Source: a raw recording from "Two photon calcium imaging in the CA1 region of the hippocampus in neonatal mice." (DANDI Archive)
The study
The authors image hippocampal area CA1 with a two-photon microscope in unanaesthetised, head-fixed mouse pups 5 to 12 days old. They ask how the activity of pyramidal cells and inhibitory interneurons relates to the pup's own movements, and whether that changes with age.

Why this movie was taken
It is one of many recordings of spontaneous activity, not chosen for what it shows, and may be uneventful. Wild-type pup 190211_190221_0, postnatal day 10, no stimulus. GCaMP6s (grey, brighter when calcium rises in active neurons) was expressed by a virus injected into the ventricle at birth, in both pyramidal cells and interneurons; no marker tells them apart. One panel, one plane in the pyramidal cell layer. The clip is 168 frames, 0 to 59.36 s, cut from a longer recording (raw frames 3114-3617 of 12500, about 8.4 Hz); each frame averages 3 raw frames, so about 0.36 s apart. Pixels are nominally 1 µm after 2x enlargement. Motion-corrected by the authors, edges trimmed, lightly smoothed, fixed contrast, bleaching not corrected; the picture may be rotated or mirrored. Body movements can shift the focal plane, and no movement times are available for this clip.

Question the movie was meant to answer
Which cells, if any, change in brightness during spontaneous activity, when, where, and singly or together?

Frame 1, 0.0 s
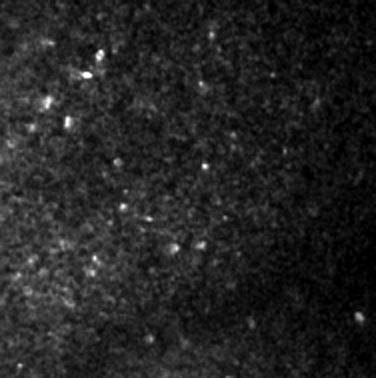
This is the CA1 pyramidal layer of a ten-day-old mouse, a sheet of tightly packed excitatory cell bodies threaded with the axons and somata of GABAergic interneurons. When a neuron fires, calcium enters through voltage-gated channels and binds GCaMP6s, which brightens within a few hundred milliseconds and fades over a second or more, so bursts register better than single spikes. In other work on the first postnatal week, twitches and sensory feedback drive early sharp waves that recruit many CA1 cells together; as perisomatic inhibition matures, population firing becomes sparser and less tied to movement. At day 10 this pup is probably in or past that transition, and the recording asks whether its cells fire singly or together without a stimulus.

At the start the network looks mostly quiet: perhaps two dozen compact bodies stand out, the brightest in a loose group on one side of the field, while most of the layer stays at a dim, grainy level with no field-wide rise. One frame cannot say whether those bright cells are firing, still clearing calcium from earlier spikes, or simply rich in indicator or unhealthy. Pyramidal cells and interneurons cannot be told apart here. The darker flank may reflect weaker expression or tilt of the layer out of the plane, rather than silence.

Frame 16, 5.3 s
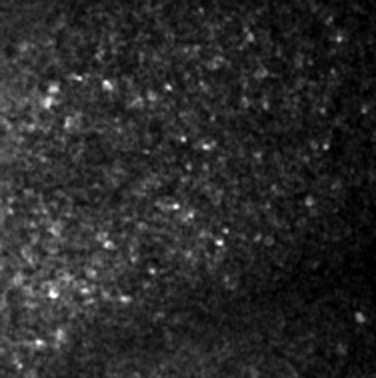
The pyramidal layer is active through relays of small, overlapping groups of cells rather than one population burst. Several scattered neurons brighten together between 0.7 and 1.8 s, others join by 2.8 and 3.6 s, and many of these dim by 5.3 s, when a partly different set is lit, now including cells across the dimmer flank. Most of the layer between them stays near baseline.

Many cells rise within about a second and fade over the next two or three, as expected for GCaMP6s after a short burst of spikes; a few hold near their peak for two seconds, so they probably fired repeatedly. Near-coincident onsets suggest shared input, probably from CA3 or entorhinal cortex, with inhibition limiting how many cells reach threshold, but this movie cannot show either.

Of the cells bright at the start, some have faded, so they were clearing calcium. One isolated cell on the dark flank changes much more slowly, losing about a quarter of its signal over these five seconds. It may be clearing a large calcium load, or drifting slightly in depth; it is not a fixed, inactive marker.

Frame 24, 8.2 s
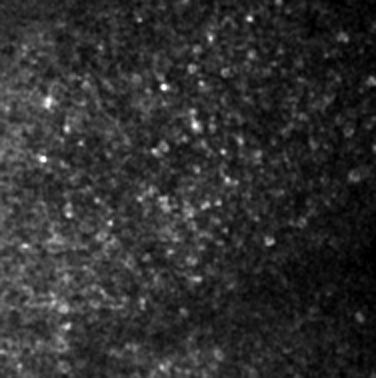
The active set in the layer turns over again and grows, from about 50 lit bodies at 5.3 s to about 70 from 6.8 s, while the signal between them also rises. Neighbouring cells take part. One cell of a touching pair is bright at 5.3 s, and its partner takes over at 5.7 s. By 6.4 s a tight cluster of two or three somata in mid-layer lights up with scattered cells elsewhere, including several in a row near the lower-expression region. The cluster holds for about a second, then fades, while another scattered group has brightened by 7.1 to 8.2 s. That slow fall fits GCaMP6s decay after brief firing, and the staggered onsets still argue against one population burst. Shared input could cause the local grouping, but with so many cells active, chance could too.

Some turnover may not be firing: short, thin processes appear at 6.4 to 6.8 s, and the isolated flank cell sinks to less than half its starting signal. Those processes could be active dendrites or axons, and the flank cell may simply be clearing calcium, but a small focus shift could also contribute to both.

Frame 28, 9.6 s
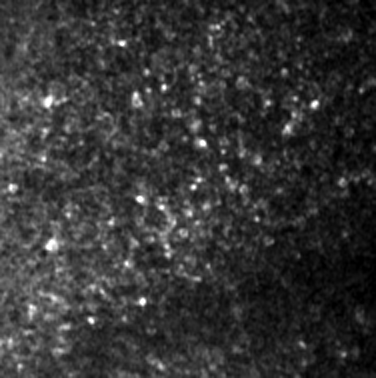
The pyramidal layer recruits its next group as a loose wave of onsets spread over about a second, with more cells overlapping than just before. A large, roughly triangular soma and several scattered cells brighten by 8.5 s. A mid-layer cell and a close pair beside it follow by 8.9 s, with others across the dimmer flank by 9.2 s and a few more by 9.6 s. Several early joiners stay bright while later ones arrive, so part of this crowding is slow GCaMP6s decay rather than simultaneous spiking. Cells active at 8.2 s, including one on the flank, meanwhile fade.

Clustered but staggered onsets would fit a brief rise in shared excitatory drive, with each cell reaching threshold at its own time; that is a guess. The triangular soma could be an interneuron, but shape alone cannot decide.

Curved processes sharpen mid-layer, so a slight focus change may contribute. Several somata stay in place while neighbours rise and fall, however, which favours calcium signals for much of the turnover.

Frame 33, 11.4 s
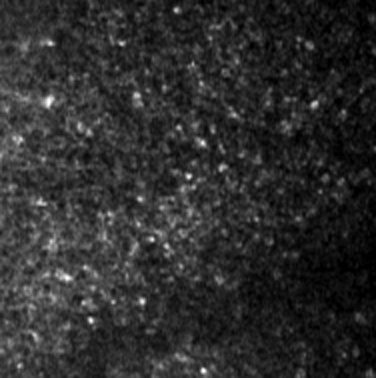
The pyramidal layer carries its loose wave to a peak and only then comes down. New cells join at 10.0 to 10.7 s about as fast as the earlier ones fade, so more bodies are lit then, about 95, than at any earlier time. From 11.0 s few cells replace those clearing calcium, and the signal between the cells falls with theirs. The large triangular soma shows the time course: it is near its peak to 10.0 s, at about half by 11.0 s and dim by 11.4 s. A bright mid-layer cell declines more gradually, and the curved process beside it also fades. These falls fit GCaMP6s decay once firing stops.

Among the late recruits, an elongated soma and a smaller neighbour light up together by 10.3 s and are already dimming by 11.4 s, while a mid-layer cell brightens over 10.3 to 10.7 s and an adjacent pair joins by 10.7 s. Neighbours may share input, but with so many cells active, chance pairing remains possible.

Several somata persist in place throughout, so a large lateral shift is unlikely; whether they are firing repeatedly or simply indicator-rich is unresolved. Inhibition or waning excitatory drive could end the wave, but neither is measured here.

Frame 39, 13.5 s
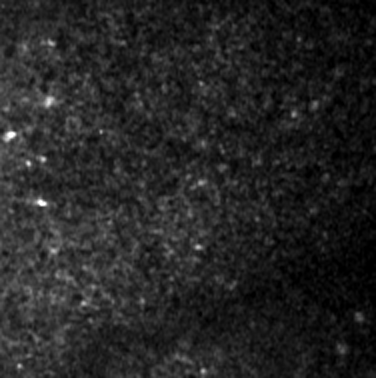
The pyramidal layer settles into a quieter state: by 12.8 s most of the scattered cells lit at 11.4 s have dimmed, and the diffuse signal between them has dropped too. Falling calcium in fine neurites, as well as in somata, would explain both, although a small focus change could contribute to the diffuse loss. Several cells hold their positions, which argues against a large shift.

A few neurons still fire against this lull. Two mid-layer cells brighten separately, by 11.7 and 12.1 s, and fade gradually. An elongated soma on the brighter-expression side rises at 11.7 s, sags by 12.8 s, then climbs again by 13.5 s, suggesting a second burst before its calcium had cleared. Two neighbours near it light up from 12.4 s and stay elevated. At 13.5 s another cell there jumps from near baseline to among the brightest within one frame, probably a strong burst. So few active cells suggest weak shared drive, perhaps with inhibition; neither is measured.

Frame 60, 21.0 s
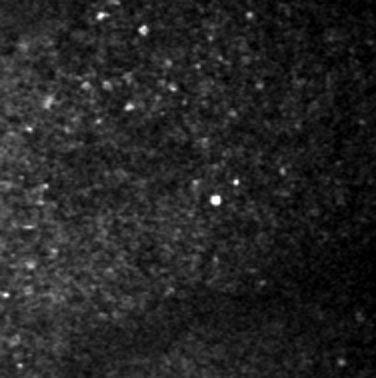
The pyramidal layer leaves its lull and recruits another scattered group over several seconds, then quiets again. Few cells are active at 14.9 s. By 16.0 s scattered neurons have brightened, and by 17.1 s about 60 are lit, including some on the dimmer flank; a similar number stays lit to 19 s as members change, and many have faded by 19.9 s. Fewer cells take part than in the wave near 10 s, and the signal between them rises far less, so this is probably a weaker and longer rise in shared excitatory drive. Staggered onsets and the many silent cells argue against one synchronous burst.

One local cluster shows the stagger: two neighbours are bright at 16.0 s, others join by 17.1 s, and another peaks at 18.5 s as the first fade. Some somata appear as rings, as expected when GCaMP6s fills cytoplasm around a dark nucleus. A movement-related focus shift could have revealed some cells, but this sequential turnover beside a persistent soma favours firing.

Late activity is sparser: one cell is strongly bright by 19.9 s, and a round mid-layer soma, a dim ring at 20.6 s, is intensely lit by 21.0 s, probably after a strong burst fired while the rest of the layer was quiet.

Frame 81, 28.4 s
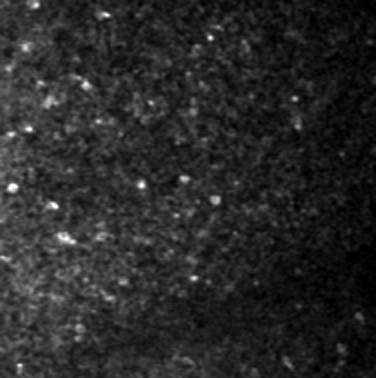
The pyramidal layer falls back into sparse firing, with a few neurons carrying prolonged calcium signals, before a new scattered group joins. The round mid-layer soma holds near its peak until 22.4 s and fades to a dim ring by about 25 s. It rises again at 27.4 to 27.7 s, so it probably fired a second, weaker burst, and is already declining at 28.4 s. A pair of nearby cells and a small mid-layer trio are bright at 23.5 s and mostly dim by 24.9 s.

Three cells on the brighter-expression side behave differently. The soma that jumped at 13.5 s rises again at 23.1 s, stays at its peak from 24.2 to 26.3 s and is low by 28.4 s. A second is bright from 25.2 s and sags after 27.0 s. A third goes from baseline to full brightness between 24.5 and 25.2 s and holds there until 28.1 s. These long plateaus, near the top of the displayed range, probably reflect repeated bursts, since one brief burst should clear sooner; cell type remains unknown.

By 28.4 s several new cells, including mid-layer ones, have brightened. Shared drive may be returning, but most of the layer remains near baseline.

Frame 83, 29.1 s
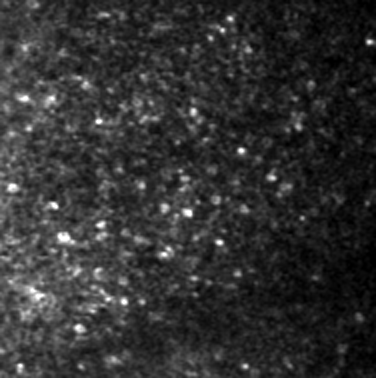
The pyramidal layer now recruits a new scattered group within about 0.7 s, confirming the return of activity hinted at by the last note. By 28.8 s more than a dozen cells have risen together, including a soma that goes from a dim ring to strongly bright in one frame and several mid-layer neurons. A second set strengthens or joins by 29.1 s, extending onto the dimmer flank. These onsets are more tightly grouped than in the 8.5 to 9.6 s wave, which suggests a brief shared excitatory drive, though most cells still do not join.

A diffuse patch on the brighter-expression side brightens with them, probably from calcium in dendrites and axons as well as out-of-focus somata. Several cells bright at 28.4 s are meanwhile fading, so the groups overlap rather than fire as one. A slight movement may contribute, but three bright somata keep their positions while neighbours change in both directions, which favours firing for most of the new cells.

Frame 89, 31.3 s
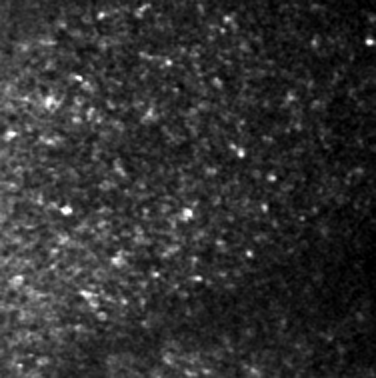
The pyramidal layer holds its population event near its peak for about two seconds, with new cells replacing those that fade. The signal between the cells is highest at 29.5 to 29.9 s, the number of lit bodies peaks at about 97 at 30.2 s, and it has fallen only slightly by 31.3 s. Continued shared excitatory drive, reaching different cells at different times, would explain this plateau better than one brief volley.

The turnover is clear in single cells. One of the brightest somata at 29.1 s, on the brighter-expression side, thins to a ring by 30.2 s and is near its surroundings by 31.3 s, and the diffuse patch near it also fades. This gradual fall fits GCaMP6s decay in somata and neurites better than an abrupt focus shift. Two touching cells strengthen by 29.9 s and are still visible, though dimmer, at 31.3 s. Another soma goes from a faint ring at 30.2 s to strongly bright at 30.6 s and stays so, probably after a burst, just as its previously active neighbour has faded. Other cells join by 30.9 and 31.3 s. A mid-layer soma stays bright throughout, so it may be firing repeatedly. Inhibition could limit how long each cell fires, but it is not measured.

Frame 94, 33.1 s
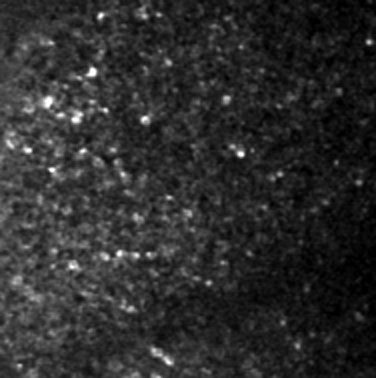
The pyramidal layer's broad event starts to wane, but cells keep joining, so a partly new set is lit as the earlier one clears its calcium. One strongly lit soma on the brighter-expression side dims to a ring by 32.3 s and is near its surroundings by 33.1 s, and the persistent mid-layer soma also fades, so its long signal was activity rather than simply high indicator content. Onsets are frequent up to 32.3 s, when several separate cells brighten, and become fewer by 33.1 s. A small cluster beside a persistently bright soma builds through 33.1 s, and a close pair near the field's edge strengthens from 32.0 s.

Four compact bodies in a row switch on in sequence: one by 31.6 to 32.0 s, a neighbour by 32.7 s, and one at each end by 33.1 s. Their delays are too long for spikes travelling along one neurite, so they are probably separate cells sharing drive, though chance alignment or slight focus drift remains possible. Mixed rises and falls beside stationary bright somata favour firing overall.

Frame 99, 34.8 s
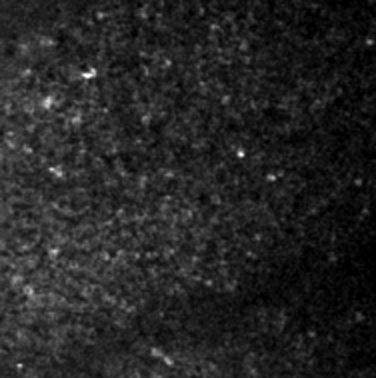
The pyramidal layer is sliding into another lull, with calcium clearing from most of the 32 to 33 s group and little new firing to replace it. The cluster on the brighter-expression side and the isolated mid-layer soma beside it dim steadily from 33.4 s. The four bodies in a row, which switched on in sequence, fade more or less together to near background by 34.8 s. Such gradual loss in fixed places fits GCaMP6s decay after brief firing, though a slow focus change could add to it.

The few new onsets often fall beside cells already lit. A body touching a bright cell strengthens by 33.4 s, another appears against a strong soma by 33.8 s and stays bright, and one of a dim flank pair jumps at 34.1 s. Neighbours may share input, but adjoining signal could also be a dendrite of the same cell. A bright cell toward the dimmer flank outlasts its fading partner, probably through stronger or repeated firing. Excitatory drive has probably waned; inhibition may contribute.

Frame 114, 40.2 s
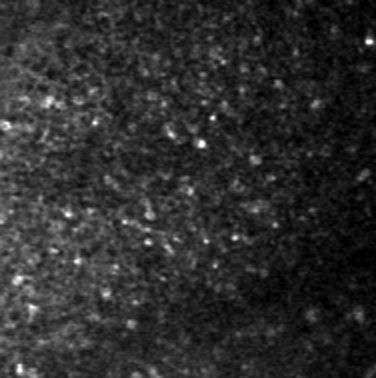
The pyramidal layer sinks into one of its deepest lulls, restarts with a few strongly active cells, then recruits a broad population event. By 36.6 s calcium has cleared from nearly all of the earlier group. One soma on the brighter-expression side is then a faint ring; by 37.7 s it is intensely bright, as is a second soma nearby. Both stay bright through 39.1 s, which suggests strong or repeated bursts, and have dimmed by 40.2 s.

A few more cells join by 38.4 and 39.1 s. Dozens are then lit by 40.2 s, including several on the dimmer flank. This wide recruitment within about a second probably reflects a surge of shared excitatory drive; nothing shows that the early cells triggered it.

A thin, beaded process also appears mid-layer and the tissue between cells looks sharper. It could be an active dendrite or axon, but a movement-related focus shift may have exposed it and some somata. Early cells that hold their positions argue against a large lateral shift, but do not exclude a small change in depth.

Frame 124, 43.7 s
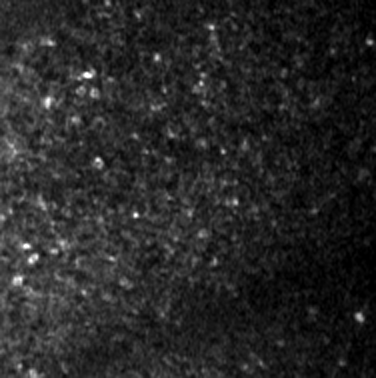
The pyramidal layer's population event grows past its 40.2 s level, peaks around 41.2 to 41.6 s, then breaks up into a few late-firing cells. By 40.9 s two round somata on the brighter-expression side have gone from near baseline to intensely bright, along with many scattered cells and the neuropil between them, as a surge of shared excitatory drive would produce. One of the two thins to a ring by 42.7 s and both are dim by 43.7 s, fitting GCaMP6s decay from cytoplasm around an unlabelled nucleus.

Late recruits follow: a soma with a short process by 41.9 s, probably a cell whose dendrite shares its calcium rise; a compact body beside the fading soma by 42.7 s; and a ring-shaped soma by 43.0 s. A small group nearby builds through 43.7 s. The isolated dimmer-flank cell does something different: it rises steadily from 40.2 s, roughly doubling its signal by 43.7 s while the rest of the layer fades. So slow a rise suggests continued firing, or a slow change in depth.

The beaded process seen at 40.2 s loses half its contrast within one frame, then fades over the next second. The abrupt drop is quicker than GCaMP6s usually decays, so brief focus movement seems likely there.

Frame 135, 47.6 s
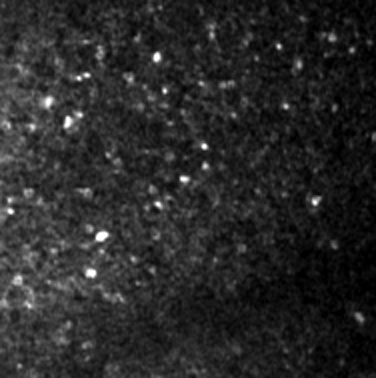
The pyramidal layer passes through another lull, then restarts with a few strongly active cells before a broad, scattered group joins. By 45.5 s calcium has cleared from most late recruits. The ring-shaped soma lit at 43.0 s fades as its neighbour rises from 45.1 s, another local handover between cells.

An elongated soma on the brighter-expression side builds in steps: faint at 44.4 s, stronger at 45.1 s, slightly lower at 45.5 s, then intensely bright from 46.2 s. This probably reflects successive bursts adding calcium before the first has cleared. A second soma nearby goes from baseline to intense by 46.9 s, as a mid-layer trio starts to rise. By 47.6 s many more are lit, including several on the dimmer flank.

A few strong cells also preceded the 40.2 s event. They may simply reach threshold first as shared drive rises; whether they recruit others cannot be tested here. Persistent somata hold position, favouring firing over a large focus shift.

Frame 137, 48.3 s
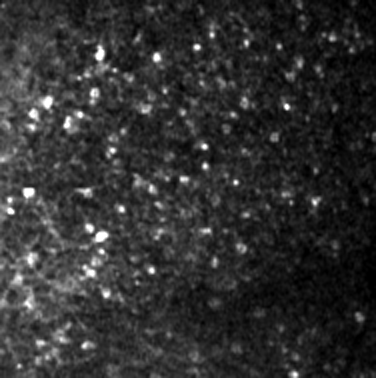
The pyramidal layer goes into a broad population event, with dozens of cells joining within about 0.7 s, a tighter recruitment than most earlier waves. Most onsets come by 48.0 s: on the brighter-expression side, one soma jumps from a dim ring to intensely bright, and another lights up beside the elongated cell that led this episode. A third is still a bright ring at 48.0 s and fills in by 48.3 s, as calcium keeps rising. Ring-shaped somata also appear toward the dimmer flank. The neuropil brightens too, which fits synchronous input and activity in many neurites, so a surge of shared excitatory drive is probable.

A long oblique process becomes visible at 48.0 s and remains at 48.3 s. It could be an active dendrite or axon, but movement may have exposed it and some somata. Several early cells, including a close pair and a mid-layer soma, are already dimming while other bright somata hold position, favouring firing for much of the change.

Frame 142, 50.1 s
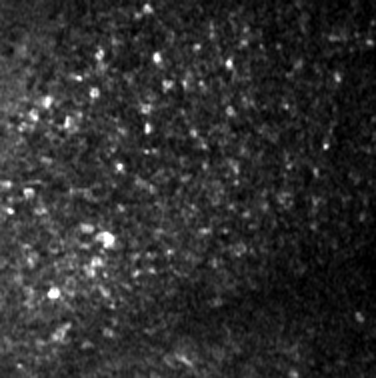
The pyramidal layer's population event holds near its peak until about 49.4 s, then begins to decay while late cells keep firing. About 100 bodies are lit from 48.7 to 49.4 s, because new cells replace those losing calcium; by 50.1 s the number and the neuropil signal have started to fall, without the whole field dropping at once. That gradual course fits waning shared drive and GCaMP6s decay. The long oblique process fades and is hardly traceable by 49.4 s, which fits calcium clearing from an active neurite somewhat better than an abrupt focus jump, though a slow return of focus remains possible.

Late onsets are spread out: one cell brightens by 49.1 s, a compact mid-layer cell by 49.4 s, and others by 49.8 s, including a small one on the dimmer flank. Beside a strongly lit soma, a touching neighbour appears faintly at 49.4 s and is intense by 49.8 s, as its partner begins to dim, another local handover. A well-separated soma rises from near baseline at 49.4 s to intense at 50.1 s, probably through a strong burst; it stands apart in space, but many other cells are active at the same time. Several somata remain bright in place, so a large lateral shift is unlikely.

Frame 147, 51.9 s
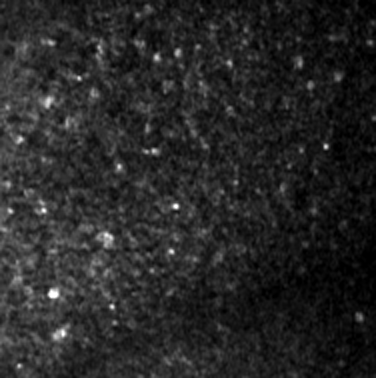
The pyramidal layer keeps sliding toward a lull, as calcium clears from the 48 s event's cells and late firing passes to scattered single cells. The brightest touching pair on the brighter-expression side declines steadily from 50.8 s to a dim, ring-like outline by 51.9 s. A mid-layer soma and a local cluster fade on a similar course, as expected for GCaMP6s decay after firing stops.

Replacements arrive one or two at a time. A cell near the edge jumps by 50.5 s and is already waning by 51.9 s, while a mid-layer soma, faint at 50.5 s, is strong from 50.8 s onward. Several more rise around 50.8 to 51.2 s, including two on the dimmer flank and one beside a steadier small body. This staggering suggests weak shared drive, with cells reaching threshold separately.

One isolated soma stays intense throughout, probably through sustained or repeated bursts. Bodies holding their positions while others rise and fall again favour firing over a focus shift.

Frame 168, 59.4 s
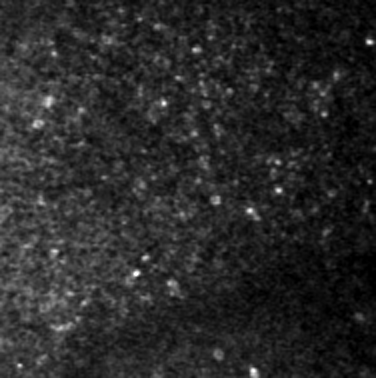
The pyramidal layer drops into another deep lull, then restarts with a new scattered group. By 53.3 to 55.5 s, calcium has cleared from most of the 51.9 s cells. The isolated intense soma dims over about three seconds, with a small second rise near 56 s, so it probably fires again weakly. A soma near the edge, lit by 53.3 s, also declines, with a small rebound, and is nearly gone by 57 s. The round mid-layer soma that was so bright at 21.0 s fires again against this quiet, rising over 54.7 to 55.5 s and dimming to a ring by 57.2 s.

Recruitment returns at 56.2 s and broadens by 57.6 s to about 40 lit bodies, mostly mid-layer and toward the dimmer flank, probably through renewed shared drive; this is well short of the broad events. Two somata at the field's edges become intensely bright, at 56.5 and 57.2 s, and stay so. By 59.4 s a cell lights up beside one already active. Thin processes visible at 58.3 s are largely lost by 59.4 s, so a small focus shift may contribute, but persistent somata hold position.

Overall, this clip shows single cells and loose, changing groups, with occasional broad events that leave many cells silent.

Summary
CA1 pyramidal cells and interneurons fire when excitatory input outweighs inhibition, and GCaMP6s reports the resulting calcium rise, lingering for seconds after a burst. Over this minute, with no stimulus, the network alternated between sparse firing and loose population events. Small groups turned over during the first 6 s and merged into a wave that peaked at 9.6 to 10.7 s. The layer quietened by 13 to 15 s, and a weaker group followed at 16 to 19 s. Broad events then came with tighter onsets, at 28.4 to 29.5 s, 40.2 to 41.6 s and 47.6 to 48.7 s. The first stayed near its peak to 31 s, with cells still joining to 33 s. Each broad event raised the signal between cells as well as in somata. Deep lulls separated them, notably near 36.6 s and 53 to 55 s, before scattered cells returned from 56.2 s.

At most about a fifth of the bodies that ever brightened were lit at once. Shared excitatory drive, with inhibition limiting recruitment, probably explains this, but neither was measured. Some changes may also come from movement in depth.

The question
The movie answers this partly. Many cells change, both singly and together. Single firing is clearest against lulls: one soma at 13.5 s, a round mid-layer soma at 21.0 s and again near 55 s, and two somata near 37.5 s. Grouped firing is clearest near 10, 29 to 31, 41 and 48 to 49 s, with cells spread across the layer, including the dimmer flank. Onsets within events often spread over a second or more, so "together" means loosely coincident, not spike-synchronous. Fixed positions exclude large lateral shifts but not small depth shifts, and cell identity and movement times are missing. The movie cannot link activity to movement, or one pup to age.

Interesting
1. Cells active in the first 5 s fire again together: 38 of 57 are active at 48 to 50 s, where chance predicts about 12, and 13 at 37.5 to 39.2 s, where chance predicts 2 to 3. They are no commoner than chance in the events near 10, 29 and 41 s. Cells that fired early the first time also tended to fire earlier the second time, though loosely. This could be a wired assembly. A returning focal depth could favour the same cells, but other quiet periods show similar background structure without them, and the isolated flank cell peaks near 45 s and is low at 38 s. Test for more repeats across the full recording, using a calcium-independent marker to track depth.

2. A few strong cells precede the 40.2 and 47.6 s events. They could be easily excited cells, or hubs that recruit others; early-born GABA neurons can act as hubs in the neonatal hippocampus [PMC7486410]. The two events have different leading cells, which weakens a fixed-leader idea, but two events are few. Test whether any cell leads repeatedly, then stimulate it singly by holographic optogenetics.

3. Adjacent cells often activate in succession, as at 5.3 to 5.7 s and 49.4 to 49.8 s, yet across the clip such succession is no commoner than when cell positions are shuffled locally. Chance is therefore the simplest reading, and shared input or lineage is not needed. A longer recording with nuclear-targeted indicator could detect a weaker effect.

